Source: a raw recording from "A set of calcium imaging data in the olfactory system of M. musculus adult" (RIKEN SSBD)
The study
In vivo two-photon GCaMP imaging of sensory neurons, their glomerular terminals and mitral/tufted cells, comparing activity during nasal airflow and during odors at several dilutions.

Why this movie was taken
It is one of many odor recordings, not chosen for its content. A living, tracheotomized adult mouse is imaged; GCaMP3 in mitral/tufted cells (dendrites in glomeruli, inferred) brightens when calcium rises. Artificial sniffing is one cycle per 0.6 s (inferred). "Hex" (hexanoic acid or hexanal, 1:100, inferred from the label) is given for 12 s; onset about 55 s is inferred from sampled trials, not recorded. Both panels show the same 302 x 24 µm strip, 0.66 µm per pixel. Top: fluorescence, lightly smoothed. Bottom: dF/F against the 48-53 s mean, 4 µm blur: black no change, red +30%, yellow +80%, white +150% or more, blue -25%, cyan -50%. There are 302 frames, 0.093 s apart, each the mean of 3 scans, covering 48.0-75.9 s of an 81 s recording. There is no motion or bleaching correction, so drift can mimic signal; detector offset is not subtracted. No structure is labelled.

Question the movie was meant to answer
Does fluorescence along the strip change around the odor period or with the sniff cycle, and if so where and when?

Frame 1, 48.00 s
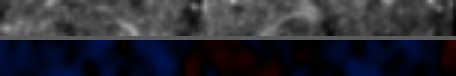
The strip crosses the input layer of a living mouse's olfactory bulb, where mitral and tufted cells probably spread their apical dendritic tufts inside glomeruli. Each glomerulus gathers axons from sensory neurons that share one odorant receptor. Those axons release glutamate onto the tufts, calcium enters the dendrites as they depolarize, and GCaMP3 brightens, while local interneurons restrain both the axon terminals and the tufts. In other work, airflow alone can drive sensory neurons, which respond to pressure as well as to odor [PMC8007577], so each sniff can pace the bulb even without odor. The experiment asks how the hexanoic acid or hexanal, expected near 55 s, alters that airflow-driven activity.

The odor has not yet arrived, but air is presumably already being drawn through the nose, so the tufts need not be silent. Textured neuropil, with brighter curved processes that are probably thick dendrites, is broken by dark gaps that could be glomerular borders, vessels or unlabelled cell bodies. The central stretch, roughly 75 µm long and so about the size of one glomerulus (median about 78 µm in adult mice [PMC12686850]), sits slightly above its own baseline mean, while the flanks sit mostly about 3% below. These small differences could mean that glomeruli occupy different phases of the sniff cycle, but noise or slight tissue drift could produce them too, and one frame cannot tell these apart.

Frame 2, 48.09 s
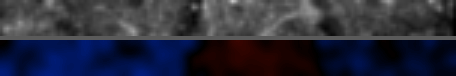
The central stretch now behaves more like a single unit. Nearly all of its neuropil sits a few percent above its baseline mean, while the tissue to the left has dropped further, to roughly 8% below its own. The change of sign falls close to the two dark gaps flanking the central stretch, where glomerular borders would be expected. That match favours the idea that its dendrites share one input: tufts in a glomerulus receive the same receptor-matched axons and, in other work, are coupled by gap junctions and by glutamate spilling between them, so their calcium tends to rise and fall together.

The left territory may be in the falling phase of its sniff response, as calcium is cleared and GCaMP3 releases it. The gaps and curved processes hold their positions, so sideways drift is a poor explanation, though a slight focus shift is not excluded. The step is small and only 0.09 s long, so a sniff rhythm remains a guess until it repeats about every 0.6 s.

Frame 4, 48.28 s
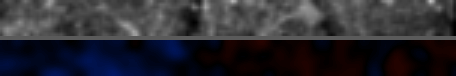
The territories now trade places: both flanks gain calcium signal while the central one, probably a single glomerulus, loses it. The left neuropil stays near its low, about 8% below baseline, until 48.19 s, then recovers about half of that within one frame. The right neuropil climbs more gradually, from slightly below its mean to slightly above in patches. The central dendrites hold their small elevation through 48.19 s, then slip back toward baseline.

Because center and flanks move in opposite directions, a brightness change across the whole strip cannot explain this. One reading is that airflow excites the flanking tufts later in the sniff, opening calcium channels there while pumps and inhibition lower calcium in the center. The left territory's fall has therefore ended, perhaps at its sniff-cycle trough. The processes hold their positions, but breathing or pulse could still shift focus unevenly, and less than half a cycle has passed, so rhythm remains unproven.

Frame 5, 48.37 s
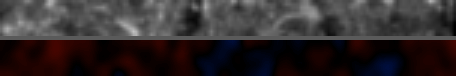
The left territory's recovery carries on through its mean: its neuropil goes from about 4% below to about 3% above, 0.19 s after its low ended. Nearly the whole territory rises together over two frames, which favours a shared drive over noise. Airflow-evoked glutamate release onto these tufts probably opens calcium channels, and GCaMP3 reports the entry.

The central dendrites continue down to about 1% below their mean. Center and left are therefore still moving in opposite directions, as sniff-phase differences or inhibition between glomeruli could produce. The patches within the center differ by only a few percent, too little to tell separate groups of dendrites from noise. The right neuropil averages near zero, with one patch dipping, so its earlier gain was not a clear territory-wide rise.

The thick processes keep their positions, and the one in the left territory stands out more as the tufts around it brighten, which rising calcium in the process itself would also do. A small focus shift is not excluded. A sniff rhythm still needs a second cycle.

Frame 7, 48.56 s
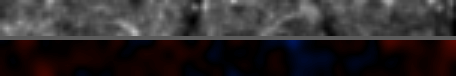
The left territory tops out and turns back: its tufts climb to roughly 6% above their mean at 48.46 s, then slip to about 2% by 48.56 s. Low to peak takes about 0.28 s, close to half a 0.6 s sniff, as expected if each airflow pulse briefly drives glutamate release onto these dendrites.

The central neuropil does the reverse, bottoming at about 2% below its mean at 48.46 s before returning toward baseline, while patches around the thick curved process stay low. Different sniff phases or inhibition between glomeruli could explain the opposition, though a change this small in the center is close to the noise of one frame.

The left territory's first step down covers only about a third of its low-to-peak range, so calcium clearance and GCaMP3 unbinding could account for it: in other cells GCaMP3 signals decay over about 0.2 s or more [PMC4630588]. Nothing here requires tissue movement, although breathing or pulse could still add to the change. A second cycle is needed to show a rhythm.

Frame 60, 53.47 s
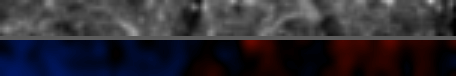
The left territory has settled into a clear rhythm. Its tufts peak about every 0.6 s from 48.46 to 53.19 s, one cycle per artificial sniff, rising 5-10% above their mean and falling 5-8% below, with no trend in size. The last cycle is typical: about 6% below at 52.91-53.01 s, about 6% above at 53.19-53.28 s, and low again by 53.47 s. The whole territory moves in phase and the swing shrinks abruptly at the dark gap, as expected if one shared, airflow-driven glutamate input paces these dendrites.

The center shows only a faint ripple, about 1% either side, which tends to peak about 0.2 s after the left. A later sniff phase or inhibition could cause that. The right tufts show no reliable sniff rhythm. They sit about 5% up at 53.28-53.47 s while the left falls, but such a rise does not recur each cycle, so it gives no phase.

The left's rise and fall each take about 0.3 s, a rounded swing that slow GCaMP3 could follow if calcium only partly clears between sniffs. The tissue does not shift sideways in step with it. A small rhythmic focus change is not excluded, but would not readily stop at one border.

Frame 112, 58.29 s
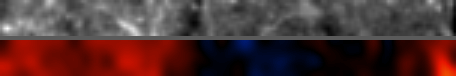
The odor reaches the bulb, and different territories take it up at different speeds. Tissue at the far right edge responds first, jumping from about 4% to 28% above its pre-odor mean between 55.32 and 55.51 s, then cycling at about 20-37%. It is probably part of another glomerulus with strong, prompt sensory input.

The left territory follows over about four sniffs. Its peaks climb from about 14% at 55.69 s to 34% by 57.45 s, while its troughs rise from 5% below the mean to about 13% above by 57.83 s. Its swing also grows, from roughly 13 to over 20 percentage points. The tufts are therefore not simply riding on a higher floor: each sniff now drives a larger calcium rise, probably because odor adds to the airflow-evoked glutamate release, while calcium and slow GCaMP3 decay carry over between sniffs. The rise ends at the dark gap, a likely glomerular border, which a focus shift would not readily reproduce.

The center sits only about 2% below its mean, too little to establish inhibition. Most of the right territory steps up about 5% as the far edge responds, but is back near 2% by 58.29 s, suggesting odor selectivity. That brief step could also be light from its neighbor.

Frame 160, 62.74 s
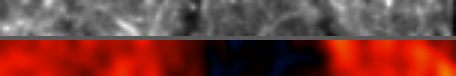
The right territory has now joined the odor response, building gradually from about 59 s. Averaged over a sniff, its neuropil goes from about 4% above its pre-odor mean near 58.5 s to 8% at 60 s, 13% at 61 s and 18% at 62 s. In the last cycle it dips to about 16% at 62.46-62.55 s and reaches 29% by 62.74 s. The rise stops at the dark gap beside the center, which stays within about 2% of its mean, while the left keeps its raised floor and large swing. Focus drift explains less well a gain confined to one territory.

Such a slow start could mean that odor accumulates at weakly tuned receptors, or that early inhibition of these tufts fades. In other work, glutamate release onto mitral and tufted dendrites can itself build up sniff after sniff, including in one example with hexanoic acid [PMC8059884]. The movie cannot separate input from circuit effects.

The right has also gained a sniff rhythm that was not detectable before odor, now around 10 percentage points per cycle. It runs slightly ahead of the left, by less than 0.1 s on average, so the two glomeruli may receive their peak input at different moments of the same sniff.

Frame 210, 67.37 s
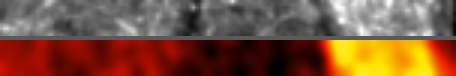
The right territory has climbed to a strong odor response and is still climbing. Averaged over a sniff, its neuropil rises from about 26% at 63 s to 44% at 65 s and 66% at 67 s, more than doubling. The climb steepens after about 66.5 s. The response fills about 70 µm between dark borders, as expected for one glomerulus.

The sniff rhythm grows with the response. The right swings about 12-18 percentage points around its rising trend, for example from 73% at 67.00 s to 61% at 67.19 s and back to 74% at 67.37 s, so each sniff still delivers a distinct pulse of input on top of calcium carried over from earlier ones. It peaks about 0.1 s before the left, a lead kept over many cycles, which supports different input timing in the two glomeruli. The left tufts swing steadily between about 12% and 32%, without the right's growth, so the same odor recruits a stable response in one territory and a facilitating one in the other.

The central neuropil has risen from its mean to about 5% above it by 67.37 s, which bleaching cannot explain. Fading inhibition or light from its bright neighbor could contribute. A 12 s odor would end about now, but the right shows no decline yet.

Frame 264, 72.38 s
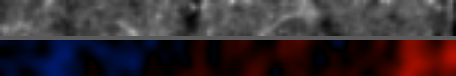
The odor response ends, but not everywhere at once. The right tufts first surge, climbing from about 74% at 67.37 s to a peak near 100% at 68.48 s, although the left reaches its last full peak at 67.65 s and then loses its raised floor by about 69 s. The right then collapses: still about 76% at 69.13 s, half that is gone by 70.0 s, and it is near 10% by 71.2 s and within about 5% of baseline by 72.38 s. With odor gone, glutamate release would fall, the dendrites would repolarize, and pumps would clear calcium as GCaMP3 releases it. The late surge could mean that inhibition driven by neighboring glomeruli lifts before the right's own input fades, or that odor leaves its receptors slowly.

The center stays raised by about 8% after the left's response falls, which also fits release from inhibition. Light from the bright neighbor is a weaker explanation, since the center stays up as the right darkens.

A band at the right territory's outer edge fades more slowly, from about 85% to 16%, as lingering calcium or input would do. The left tufts undershoot: by 72.2-72.5 s they swing from about 1% above to 8% below their pre-odor mean. Sensory adaptation or lasting inhibition could weaken their airflow drive. Bleaching of the whole strip fits poorly with a raised center.

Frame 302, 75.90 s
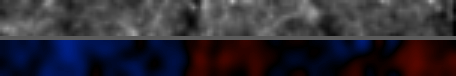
The bulb has largely returned to its airflow-driven rhythm without the odor response. The left tufts still follow every sniff: their neuropil rises from about 8% below its pre-odor mean at 75.25 s to 1-2% above it at 75.53 s, then sinks to about 7% below by 75.81 s. The swing, about 9 percentage points, is smaller than the 13 or so before odor and sits about 4% lower on average. These dendrites probably still receive airflow input, weakened by lingering sensory adaptation or inhibition.

Rise and fall each take about 0.28 s in this last cycle, much as before odor, so the rhythm keeps its shape while losing size. A change in focus could lower both offset and swing, so it is not excluded by this movie alone.

Most right tufts stay near or slightly below baseline, and the center drifts down from about 6% to 3% above its mean. The right's outer band has faded further, from about 16% to 8%, and the far edge to about 4%. That slow, continuing decline is as expected for lingering calcium or waning input there.

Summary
Sensory axons carrying one receptor type converge on a glomerulus and release glutamate onto mitral and tufted dendrites, where GCaMP3 reports the resulting calcium rise. Four territories, probably parts of separate glomeruli, behaved differently. Before odor, the left tufts swung about 6-7% either side of their mean every 0.60 s, one cycle per sniff, probably driven by airflow. The far right edge responded first, jumping to about 28% by 55.5 s. The left built up over four sniffs from about 55.5 s, until it cycled between about 12% and 35%. The right tufts climbed slowly from about 59 s, reached about 66% by 67 s, surged to 100% at 68.5 s, then fell to half by about 69.4 s and to 10% by 71.2 s, as expected if input ceased and calcium was cleared. The center barely changed during odor, then rose about 8% as it ended. By 72-76 s the left still swung with each sniff, but smaller and about 4% lower.

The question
Around the odor period, yes, clearly: the far edge from 55.4 s, the left from about 55.5 s to 68 s, and the right from about 59 s to 71 s. Size, boundaries and reversal argue against drift, and three other trials of the same strip repeat the sequence. Attribution to odor remains inferred, because valve timing was not recorded and no blank trial was available.

With the sniff cycle, yes: the left follows it in every cycle from start to end, its swing growing from about 13 to over 20 percentage points during odor. The far edge is also modulated. The right gains a rhythm only during its response and leads the left by about 0.1 s. Sideways tissue movement at the sniff rate is negligible and rise and fall are rounded, so movement is not needed, though a small focus contribution is possible. No airflow trace fixes the absolute phase.

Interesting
First, the right ramps for about 8 s, steepens roughly threefold near 66.5-67 s, and peaks as the left's response is ending. The center rises at about the same time, and all of this recurs in the other trials. Release from inhibition driven by neighboring glomeruli would fit. The slow ramp itself may be input: glutamate onto these dendrites can build up over sniffs, and suppressed responses usually reflect reduced glutamate [PMC8059884]. I am confident of the pattern, not of the cause. Imaging glutamate or sensory terminals with a recorded odor trace would separate input from bulbar processing.

Second, the same odor gives one glomerulus a prompt step, one a four-sniff build-up and one a ramp, with sniff timing that differs by about 0.1 s. Receptor affinity, odor accumulation in the nose or circuit effects could set these. Confidence in the differences is high; varying sniff rate and concentration with a faster indicator would test the cause.

Third, after odor the left sits low with a smaller swing while the center sits slightly high. Both offsets repeat in the other trials, so random focus drift is unlikely. Sensory adaptation on the left is plausible, since prolonged odor reduces later responses through the periphery [PMC4585128], and release from inhibition could raise the center. Confidence in the offsets is moderate and in their causes low. Blank trials, then local GABA receptor block, would help.

